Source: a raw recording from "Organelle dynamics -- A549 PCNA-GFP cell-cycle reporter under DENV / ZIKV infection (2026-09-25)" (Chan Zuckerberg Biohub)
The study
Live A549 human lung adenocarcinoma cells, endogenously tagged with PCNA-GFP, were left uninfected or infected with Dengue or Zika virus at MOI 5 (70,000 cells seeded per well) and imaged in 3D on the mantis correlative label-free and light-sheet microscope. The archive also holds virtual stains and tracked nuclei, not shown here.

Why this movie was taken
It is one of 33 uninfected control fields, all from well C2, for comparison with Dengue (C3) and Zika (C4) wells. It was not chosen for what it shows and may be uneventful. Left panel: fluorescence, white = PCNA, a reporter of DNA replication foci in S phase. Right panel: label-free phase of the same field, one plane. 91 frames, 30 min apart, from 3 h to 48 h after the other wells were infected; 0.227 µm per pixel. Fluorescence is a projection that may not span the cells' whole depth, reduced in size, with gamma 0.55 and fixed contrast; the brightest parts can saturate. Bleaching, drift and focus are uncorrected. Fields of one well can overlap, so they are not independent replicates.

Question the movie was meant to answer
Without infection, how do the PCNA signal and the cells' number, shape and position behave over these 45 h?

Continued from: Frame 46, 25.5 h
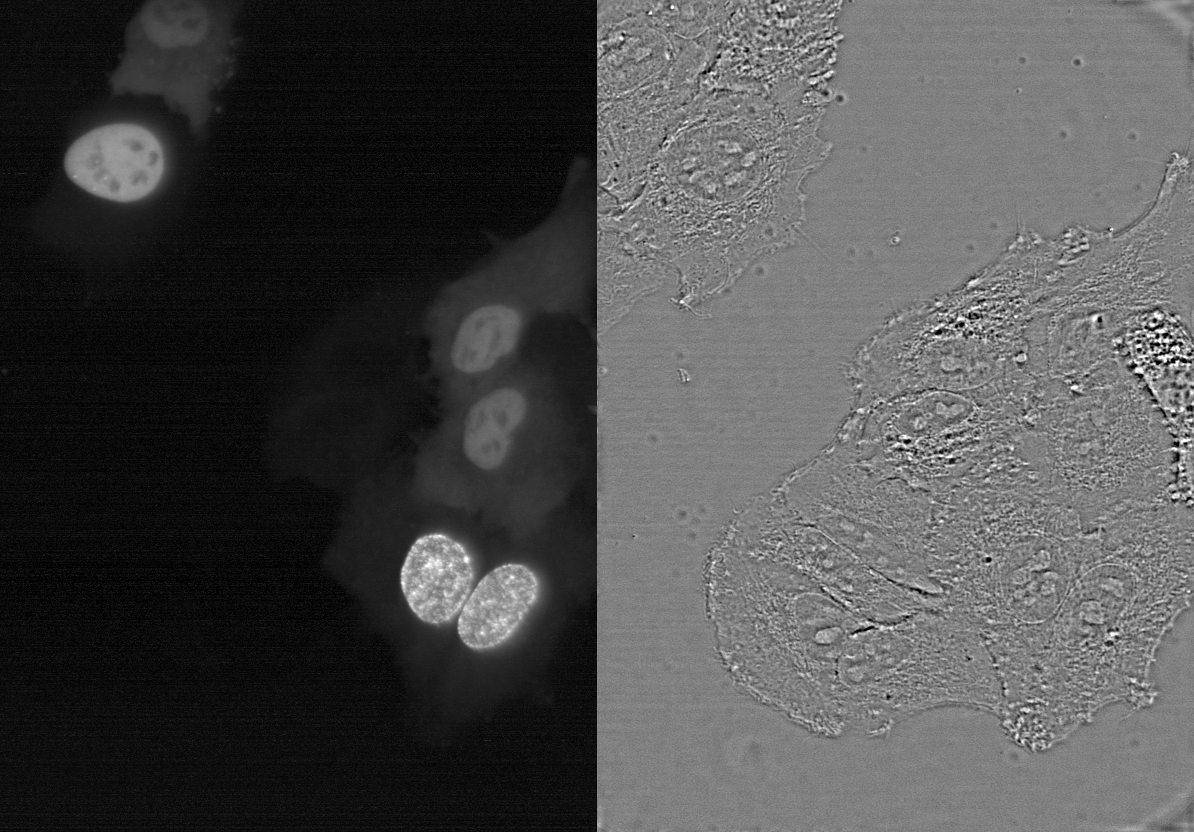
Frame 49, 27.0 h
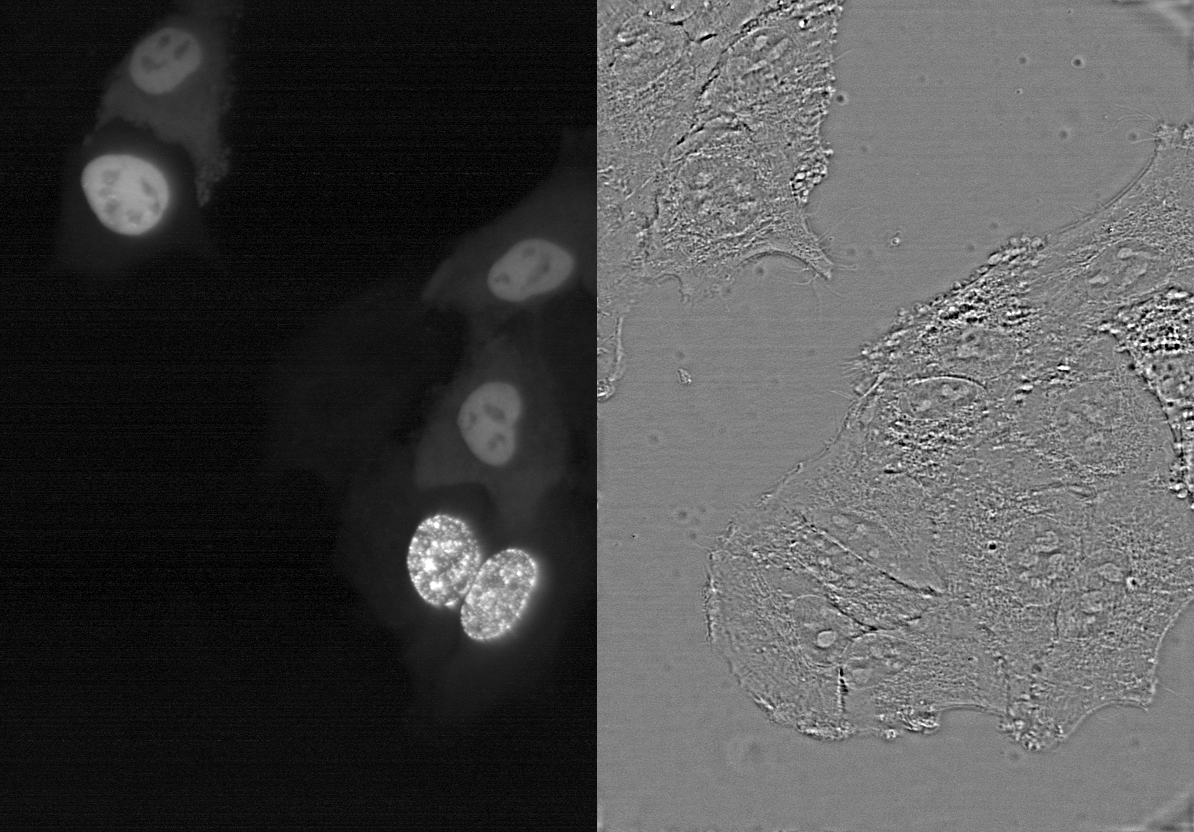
The new sisters from the former neighbour's division settle into G1 while moving apart. Their nuclear PCNA stays smooth around dark nucleoli, and their nuclei have filled out as import continues. The upper daughter's nucleus shifts about one nuclear length toward the process it sent out earlier, while its sister stays nearly in place. That process therefore probably became the leading edge, with adhesion and traction pulling the cell body after it.

The older sisters now differ more clearly. The left one's PCNA gathers into large, bright clusters by 27.0 h, suggesting entry into late S about 11 h after S began. The right one keeps finer and rim-lying foci, in line with its later start.

The lower cell of the upper pair has distinct nucleoli and no rounding, so its G2 is now about 6.5 h. A handful of tiny PCNA foci have lasted near its rim and nucleoli since 20.5 h, whereas the former neighbour lost its last ones within about an hour of finishing S. They may mark unreplicated or damaged DNA that holds back mitosis through the G2 checkpoint, though PCNA alone cannot show this. Its free margin draws into a concave edge ending at a pointed corner, probably actomyosin tension between adhesions. The uppermost cell's daughter moves farther into view with smooth PCNA, fitting G1.

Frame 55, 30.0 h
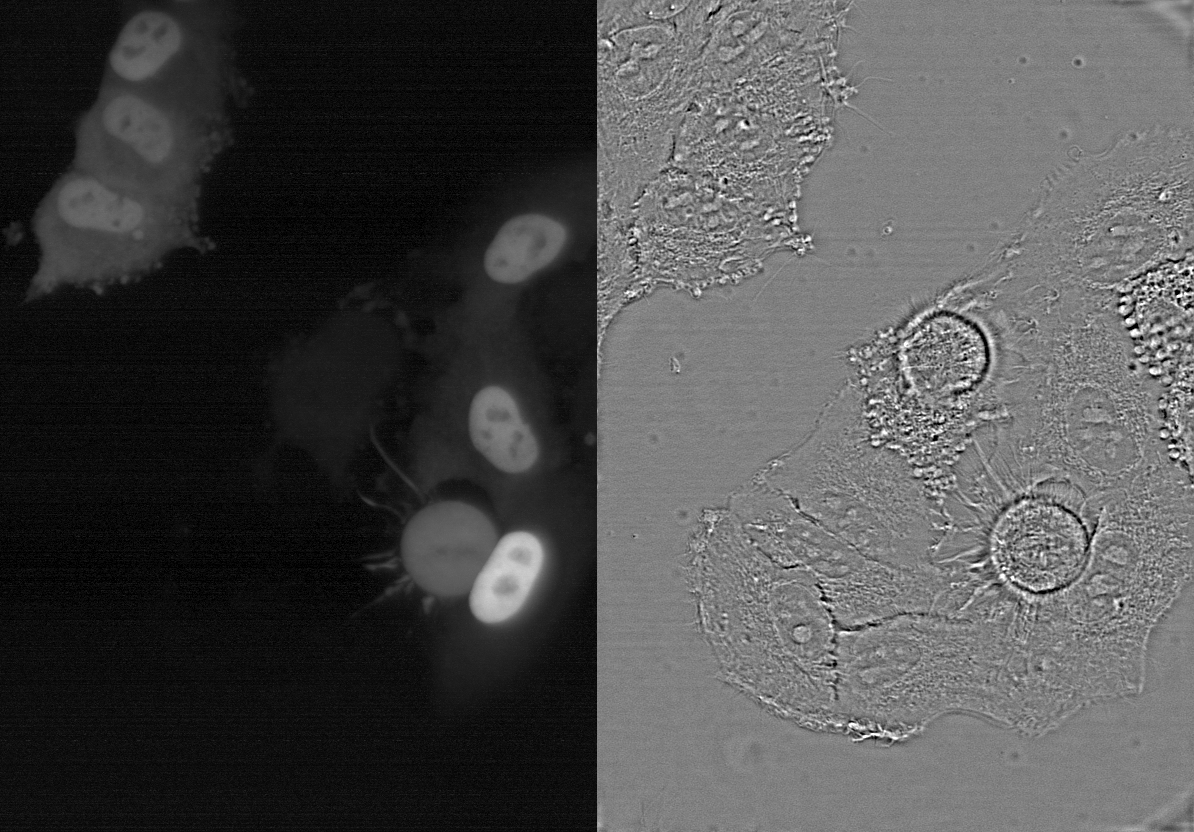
The long G2 of the lower cell in the upper pair proves to be a delay, not an arrest. After 6.5 to 7 h of nearly smooth PCNA, it rounds by 27.5 h and is two lobes by 28.0 h. Its daughters bleb as they respread and rebuild nuclei, but at 30.0 h much PCNA is still cytoplasmic, so nuclear import is probably incomplete. From about 29.5 h a small PCNA-positive body lies just off the lower daughter's nucleus, possibly a micronucleus.

The older sisters finish S within about 30 min of each other. Coarse foci give way to smooth PCNA with a few last spots by 28.5 h in the left and 29.0 h in the right. Their S phases lasted roughly 12 to 13 and 10.5 to 11.5 h, so the later starter largely caught up. The left sister is already rounded at 30.0 h, with dispersed PCNA and a faint dark band that is probably a metaphase plate. Its G2 took only about 1.5 h and its whole cycle about 22 h; the right sister remains in G2.

A PCNA-poor cell nearby also rounds by 30.0 h, probably for mitosis.

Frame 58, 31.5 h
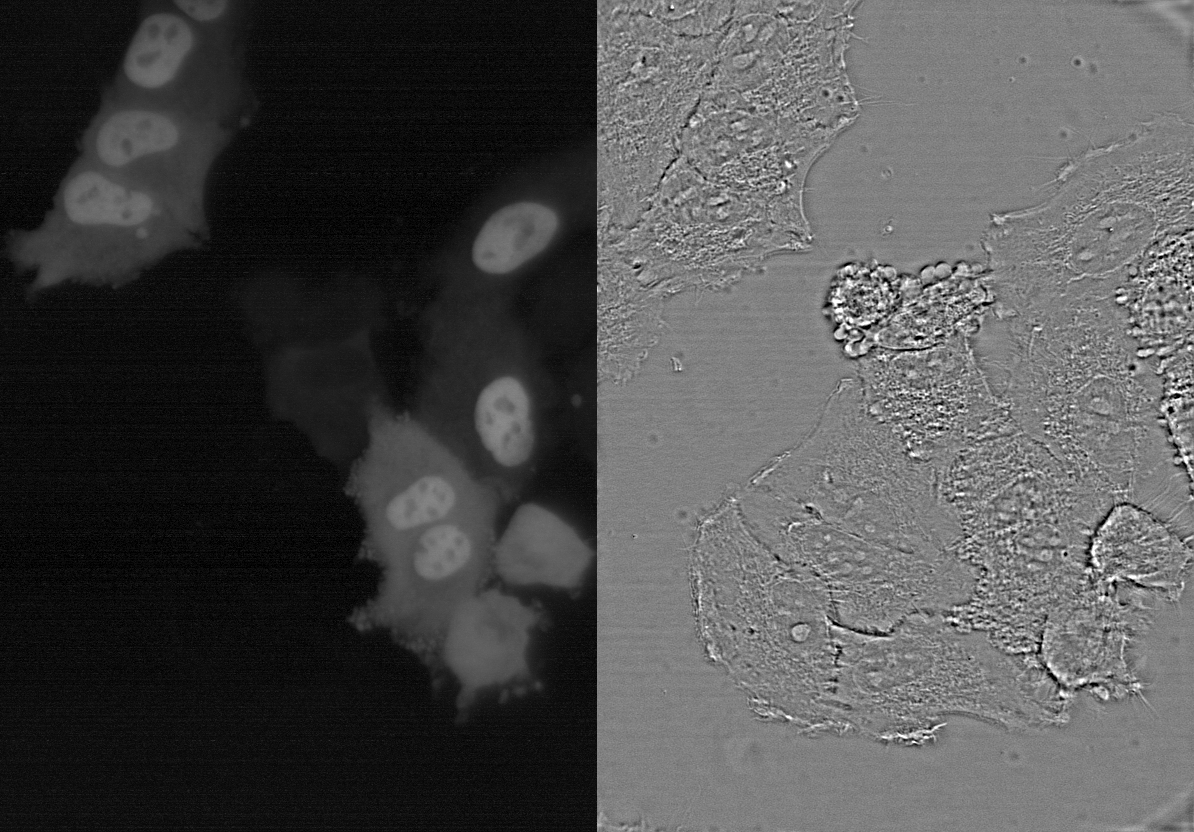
The second sister from the 8.5 h division follows its sibling through mitosis about an hour later. The left sister divides along the axis its metaphase plate predicted, giving two blebbing daughters by 30.5 h, whose small nuclei show clear dark nucleoli by 31.0 h. The right sister still has an intact, smooth nucleus at 30.5 h. By 31.0 h it is contracted and teardrop-shaped on retraction fibres, with PCNA throughout the cell, and by 31.5 h it is two compact daughters whose nuclei are not yet clearly refilled. Its G2 lasted about 2 h and its cycle about 23 h, against 22 h for its sister, so their staggered G1 exits were largely evened out later.

The PCNA-poor cell that rounded at 30.0 h is two distinct blebbing bodies by 31.5 h, above the flat cell it was paired with, supporting mitosis. One apparent daughter is elongating while the other stays compact, so its survival is uncertain.

The upper-left daughters lose most blebs, and the lower one extends a process that broadens, probably as actin-driven protrusion takes over. Much PCNA remains cytoplasmic. The sisters born near 24.5 h remain without foci, probably in G1.

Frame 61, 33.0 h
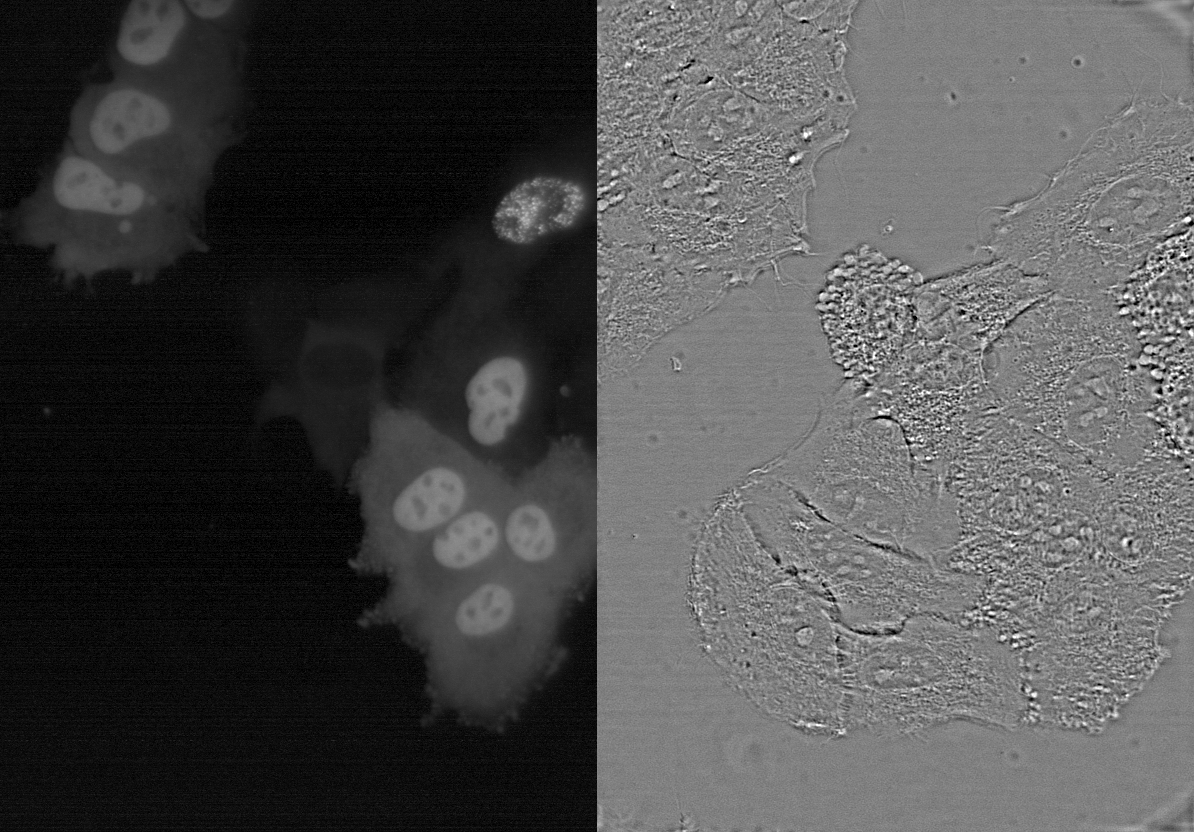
The upper of the two sisters born near 24.5 h commits to S phase. Its PCNA is still smooth at 32.5 h, but by 33.0 h many bright foci surround its dark nucleoli, so clamps have loaded at many replication sites within about 30 min. Its G1 lasted roughly 8 to 8.5 h; its sister stays smooth, another staggered entry.

The newest daughters, compact at 31.5 h, have respread with small, reformed nuclei and nucleoli by 32.0 h. These nuclei enlarge and brighten as import continues, and all four granddaughters remain packed together.

In the delayed-G2 cell's progeny, cytoplasmic PCNA falls. The lower daughter has a lobed nucleus with two small, round PCNA-positive bodies beside it, one at its tip and one detached. They are probably micronuclei, which form at mitotic exit from lagging chromosomes or fragments [PMC6505630], though cytoplasmic debris is possible.

The compact PCNA-poor daughter broadens while its partner flattens, making survival more likely. At the upper left, a PCNA-poor cell retracts by 32.0 h, is rounded at 32.5 h and respreads by 33.0 h: probably another mitosis, with daughters unresolved.

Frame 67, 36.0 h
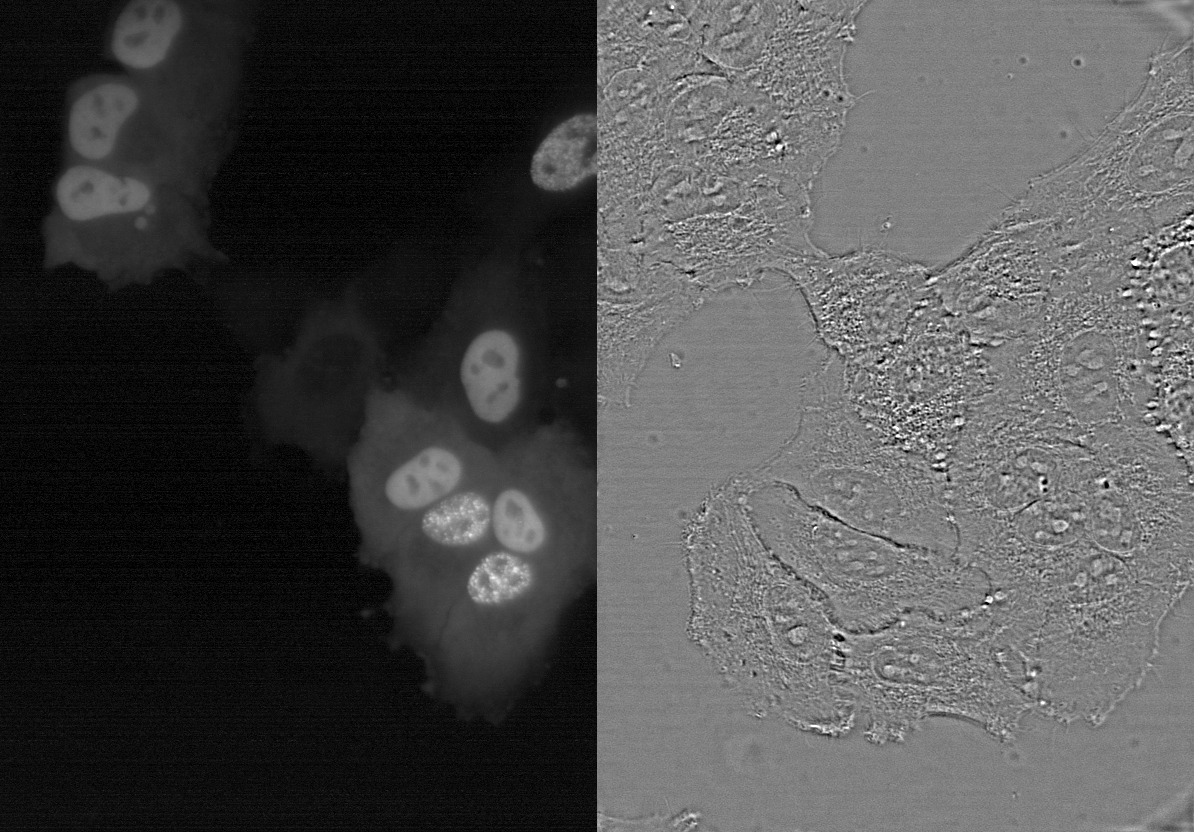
Two of the four granddaughters packed together commit to S phase. The one nearest the free margin has foci by 35.5 h, and its central neighbour shows the first ones then and a dense set by 36.0 h. Born at about 30.5 to 31.5 h, they spent only about 4 to 5.5 h in G1, against 7 to 10 h for their mothers. Carry-over of CDK activity or growth signals from the mother may explain this. The other two stay smooth, as does the cell born near 24.5 h, whose G1 now exceeds 11 h; its sister keeps replicating. A nucleus partly in view beside the uppermost cell's daughter, probably her sister, forms foci by 35.0 h, while that daughter stays smooth.

The compact PCNA-poor daughter flattens by 34.5 h, so it survived, and PCNA-poor cells now link the two islands. Its partner blebs strongly at 35.0 h and is flat by 35.5 h, having already blebbed and flattened since 33.0 h without dividing, so a burst of blebbing alone is weak evidence of mitosis in these cells.

At the upper left, both small PCNA-positive bodies persist beside the lobed nucleus, keeping micronuclei plausible. That cell's tail lengthens toward the central group by 34.5 h, then withdraws.

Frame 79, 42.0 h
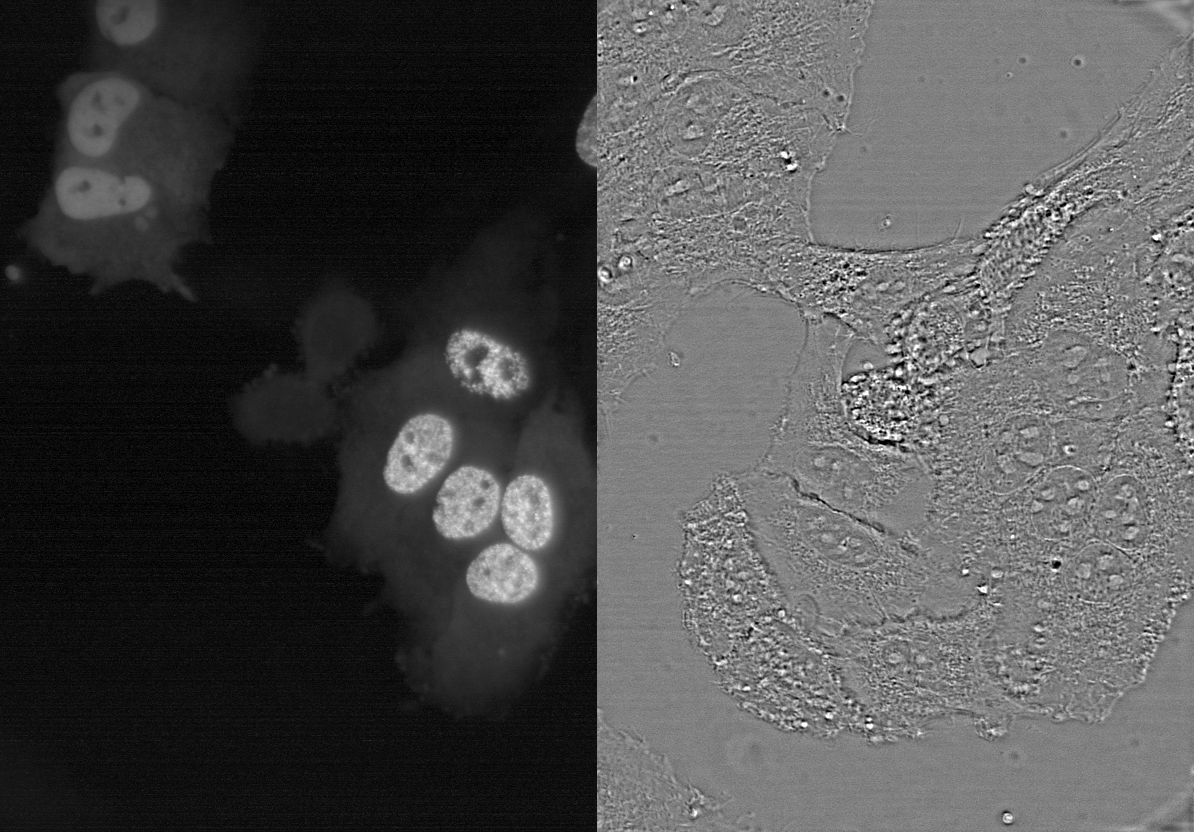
All four granddaughters are now replicating, while cells elsewhere in the field take far longer over the same decision. The right one forms foci by 36.5 h and the left by 38.0 h, giving G1 phases of roughly 5 and 7.5 h. The lower sister born near 24.5 h stays smooth through 40.5 h, then fills with foci by 41.0 h. Its G1 of about 16 h is nearly twice its sister's, so it was delayed rather than permanently arrested.

The delayed-G2 cell's daughters remain smooth 14 h after birth. In other cells, DNA damage from the mother's S phase raises p21 in her G2 and holds daughters in G1 [PMC5364389], and about a fifth of A549 cells leave mitosis with low, p21-restrained CDK2 activity [PMC11876327]; that might be happening here.

The PCNA-poor cell between the islands is round with a faint dark band at 41.0 h and two blebbing daughters by 41.5 h. This clear mitosis shows that weak nuclear signal does not mean arrest; its PCNA is probably poorly tagged. Another at the lower-left margin contracts at 40.0 h, is round, blebbing and waisted at 40.5 h, and respreads by 41.0 h, probably in cytokinesis although separate daughters are not yet resolved.

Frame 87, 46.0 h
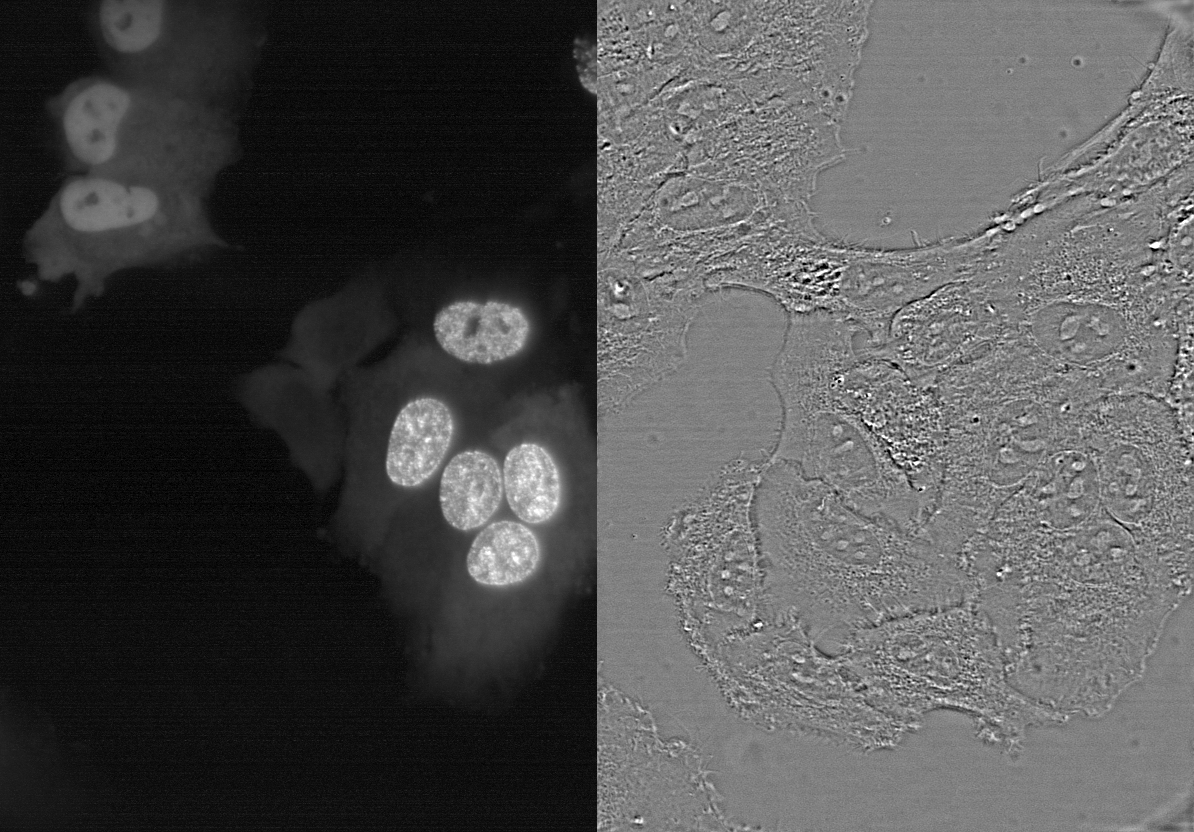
The granddaughters advance through S phase together. Their PCNA foci coarsen and brighten between about 44.5 and 46.0 h while the nucleoli become less distinct, suggesting mid S or the approach to late S, some 8 to 10.5 h after entry. The lowest nucleus has the largest clusters. The cell that entered S by 41.0 h is earlier: its patchy foci become finer and denser as the nucleus enlarges, probably as more origins fire.

The PCNA-poor daughters between the islands lose most blebs by 43.5 to 44.5 h and spread flat. They still show no nuclear enrichment 4 h after division, so their faint glow may be mostly autofluorescence rather than tagged PCNA.

The rough cell at the lower-left margin flattens into two nucleated cells with a boundary by 43.5 h, confirming that it divided around 40.5 h.

The delayed-G2 cell's daughters remain smooth 18 h after birth. Both small bodies beside the lobed nucleus stay separate from it and still hold slightly more PCNA than the cytoplasm, so micronuclei remain likelier than debris or a nuclear lobe.

